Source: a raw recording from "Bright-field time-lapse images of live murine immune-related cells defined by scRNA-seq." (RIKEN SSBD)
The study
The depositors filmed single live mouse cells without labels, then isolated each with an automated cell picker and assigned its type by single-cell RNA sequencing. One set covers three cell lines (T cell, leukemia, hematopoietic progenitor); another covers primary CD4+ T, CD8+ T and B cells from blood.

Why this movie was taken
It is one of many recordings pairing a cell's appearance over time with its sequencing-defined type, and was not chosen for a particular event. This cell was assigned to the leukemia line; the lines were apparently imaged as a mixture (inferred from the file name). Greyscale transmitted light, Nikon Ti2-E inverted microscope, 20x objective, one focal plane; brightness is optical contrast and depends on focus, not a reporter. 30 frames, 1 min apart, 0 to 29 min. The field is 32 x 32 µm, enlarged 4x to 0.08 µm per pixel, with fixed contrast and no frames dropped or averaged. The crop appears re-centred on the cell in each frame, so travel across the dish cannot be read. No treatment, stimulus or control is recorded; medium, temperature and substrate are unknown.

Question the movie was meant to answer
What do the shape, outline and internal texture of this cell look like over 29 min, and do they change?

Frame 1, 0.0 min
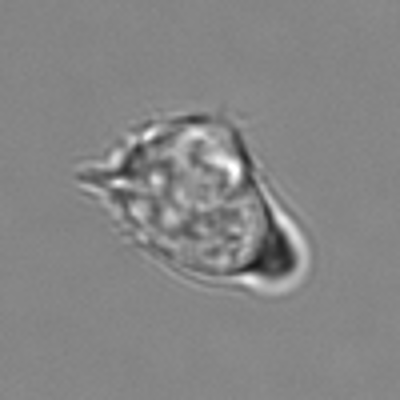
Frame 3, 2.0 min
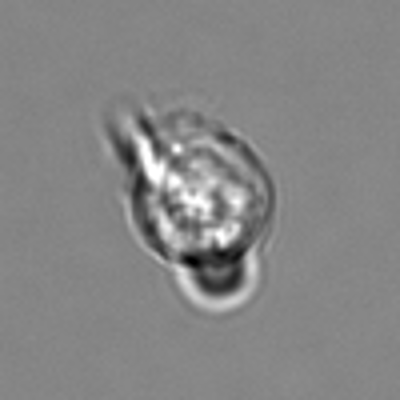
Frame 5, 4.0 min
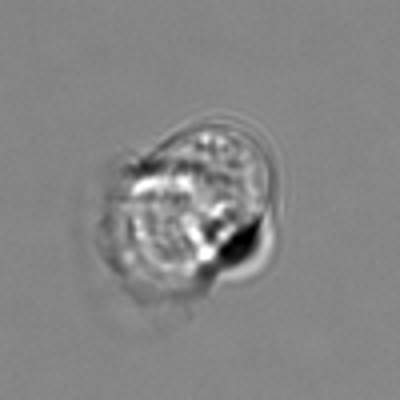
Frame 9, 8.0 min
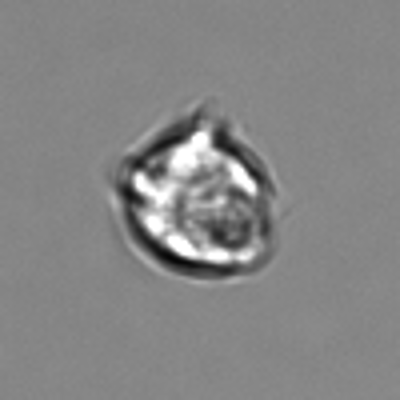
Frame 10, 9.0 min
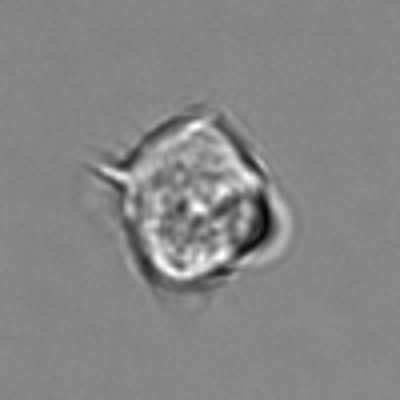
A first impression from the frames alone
The cell seems to switch from swivelling around its knob to holding a fixed body-knob axis at about 15-16 min. Seen: by eye, the knob swings about 150° around the body before 15 min. It goes one way to 3 min, mostly the opposite way to about 12 min, then part of the way back at 15 min. From 16 min to the end it stays within about 35°, even though the body keeps changing shape, stretches and makes its longest run. The change falls within a minute of the knob's first release from its fixed spot. Inference: the cell may go from a loosely tethered, unpolarised state to a stable front-rear axis without any recorded stimulus, with release of the rear adhesion as the switch. The notes describe single pivots but not this two-phase pattern. A change in how the cell rests on the dish, or passive flow lining the cell up behind a tether, could give the same result.

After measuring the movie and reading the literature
Leukemia cell pivots on stuck tail, then straightens
In one film, a mouse leukemia cell swings through about 150 degrees around a tail knob held at one spot for 14 minutes, then moves on in jumps with the knob pointing nearly the same way, but two comparable films do not show this order and nothing shows that coming unstuck caused it.

First, what stands against the idea: the proposed switch was seen once, in one cell, and in 0 of 2 other leukemia films with a knob. The reader's test against flow cannot be run, because no neighbour or debris is in view.

The pattern itself is real. The crop follows the cell, but the faint background places all 30 frames on one map: 197 of 197 frame pairs agree, 48 of them across the first jump, and rotated frames could not be linked. Cropping, splicing or enlargement is therefore unlikely to have made it; one frame a minute does hide how each jump happens.

On that map the dark knob holds one spot for 14 minutes (0.75 um rms) while the body swings round it over 148 degrees. Between 14 and 15 minutes the knob jumps 6 um. From 16 minutes the body-knob axis stays within 40 degrees, through a second hold, two more jumps and a third hold. All three large steps run along the axis. In two frames a thin fibre behind the knob points roughly back to the second site. This looks like a sticky rear, or uropod, giving way under tension. Holding and jumping are seen; adhesion, tension and polarity signals are untested.

The change in angle has moderate support. Steps shrink from 18 to 4 degrees a minute, with the best split at 16 minutes (p=0.017). But angle variance is not beyond a random walk (p=0.12-0.31), in a test with only 40% power, and the knob sits farther from the body later; as sideways displacement the contrast has p=0.06.

Release as the cause does poorly. The knob is held again for nine frames without renewed swinging. In plate3_8 the axis is steady before release (SD 9.8 degrees) and looser after (15.1). In plate11_65 the axis turns about 170 degrees while the knob moves. The body's outline also turns from mostly dark to mostly bright at 14 minutes, so a change in how the cell rests on the dish may come first. A speck in plate3_8 that I first took as motionless cannot exclude flow: after debris was masked, specks from 21 minutes lay about 7 um away.

The record says nothing of this, and no source paper was found. The nearest paper opened describes T-cell rears held by LFA-1 until tension breaks the link (PMC2994845). What remains new is one measured pivot followed by a steadier axis. Many knob-bearing cells, aligned on their first release and filmed faster with debris in view, would be needed to test a switch.

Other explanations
1) Wandering front with no discrete state change, about 40%. For: variance tests p=0.12-0.31. Against: step-size test p=0.017.
2) Change in how the body rests on the dish, about 35% as a contributor, not exclusive of the best explanation. For: bright outline on 19-50% of the perimeter at 4-13 min, 85% at 14 min, 77-100% later, so the change comes at or just before the release. Against: outline also bright (53-75%) at 0-3 min while the body swung. Background contrast is steady (1.41-1.50), a weak check on refocus because it includes camera noise.
3) Passive flow lining up the cell, about 10%. The reader's test cannot be run: no neighbour or debris in this film. Against: body moves in several directions in phase 1, rests between jumps, knob recoils 2.5 um at 27-28 min. Not excluded by plate3_8: with debris masked, a speck there is still to 0.25 um in 7 frames (11-20 min), but specks from 21 min lie about 7 um away, so either it moved or registration slipped. My first reading that it never moved was circular, since the speck had helped the registration, and is withdrawn.
4) Crop or splice artefact, under 3%.
5) Knob is a stuck particle or second cell, under 10%: it draws out into a neck continuous with the body at 16-17 and 22-23 min.

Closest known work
Nearest, PMC2994845 (opened at passages): T cells whose rear LFA-1 adhesions fail to detach form thin rear extensions until tension ruptures the link and the trailing edge releases. Same: held rear, thin fibre, release as the front moves on. Differs: human T cells on ICAM-1 with calpain inhibited; no body-axis angle. Left as new here: only the measured pivot angle and its later narrowing, in one cell.
PMC8058417 (opened at passages): front-attached/rear-detached or the reverse sets lymphocyte orientation under flow. Differs: imposed flow.
PMC9763939 (opened at passages): B-leukemia lines with uropods; failed uropod de-adhesion as likely cause of elongation under ROCK inhibition. Differs: confinement, no pivot in the passages read.
PMC7010256 (opened at passages): CLL cells polarise spontaneously with a uropod (10-38%). Differs: no anchoring or angles.
PMC3808352 (opened at passages): neutrophils lacking filamin-A polarise but retract the tail poorly. Differs: chemoattractant, mutant.
PMC5863766 (abstract only): rear-driven start of migration is raised for repellents. Differs: guidance cue.

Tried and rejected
Border-strip correlation failed on large crop jumps. Automatic knob following failed in plate11_65 and at 24 min of plate3_8; hand seeds used. Debris as proof of a fixed frame was withdrawn after masking the debris. plate3_8 registration is weaker than this film's: only 2 pairs link 10 to 11 min and 9 link 20 to 21 min, and a wider mask places only 11 of 30 frames, so its jump sizes are provisional; its angles do not depend on registration. Same variance test in the others: plate3_8 p=0.48, plate11_65 p=0.64, at low power. Travel along the axis rises only weakly after release (mean cosine -0.21 to 0.21). High-gain view saturated.

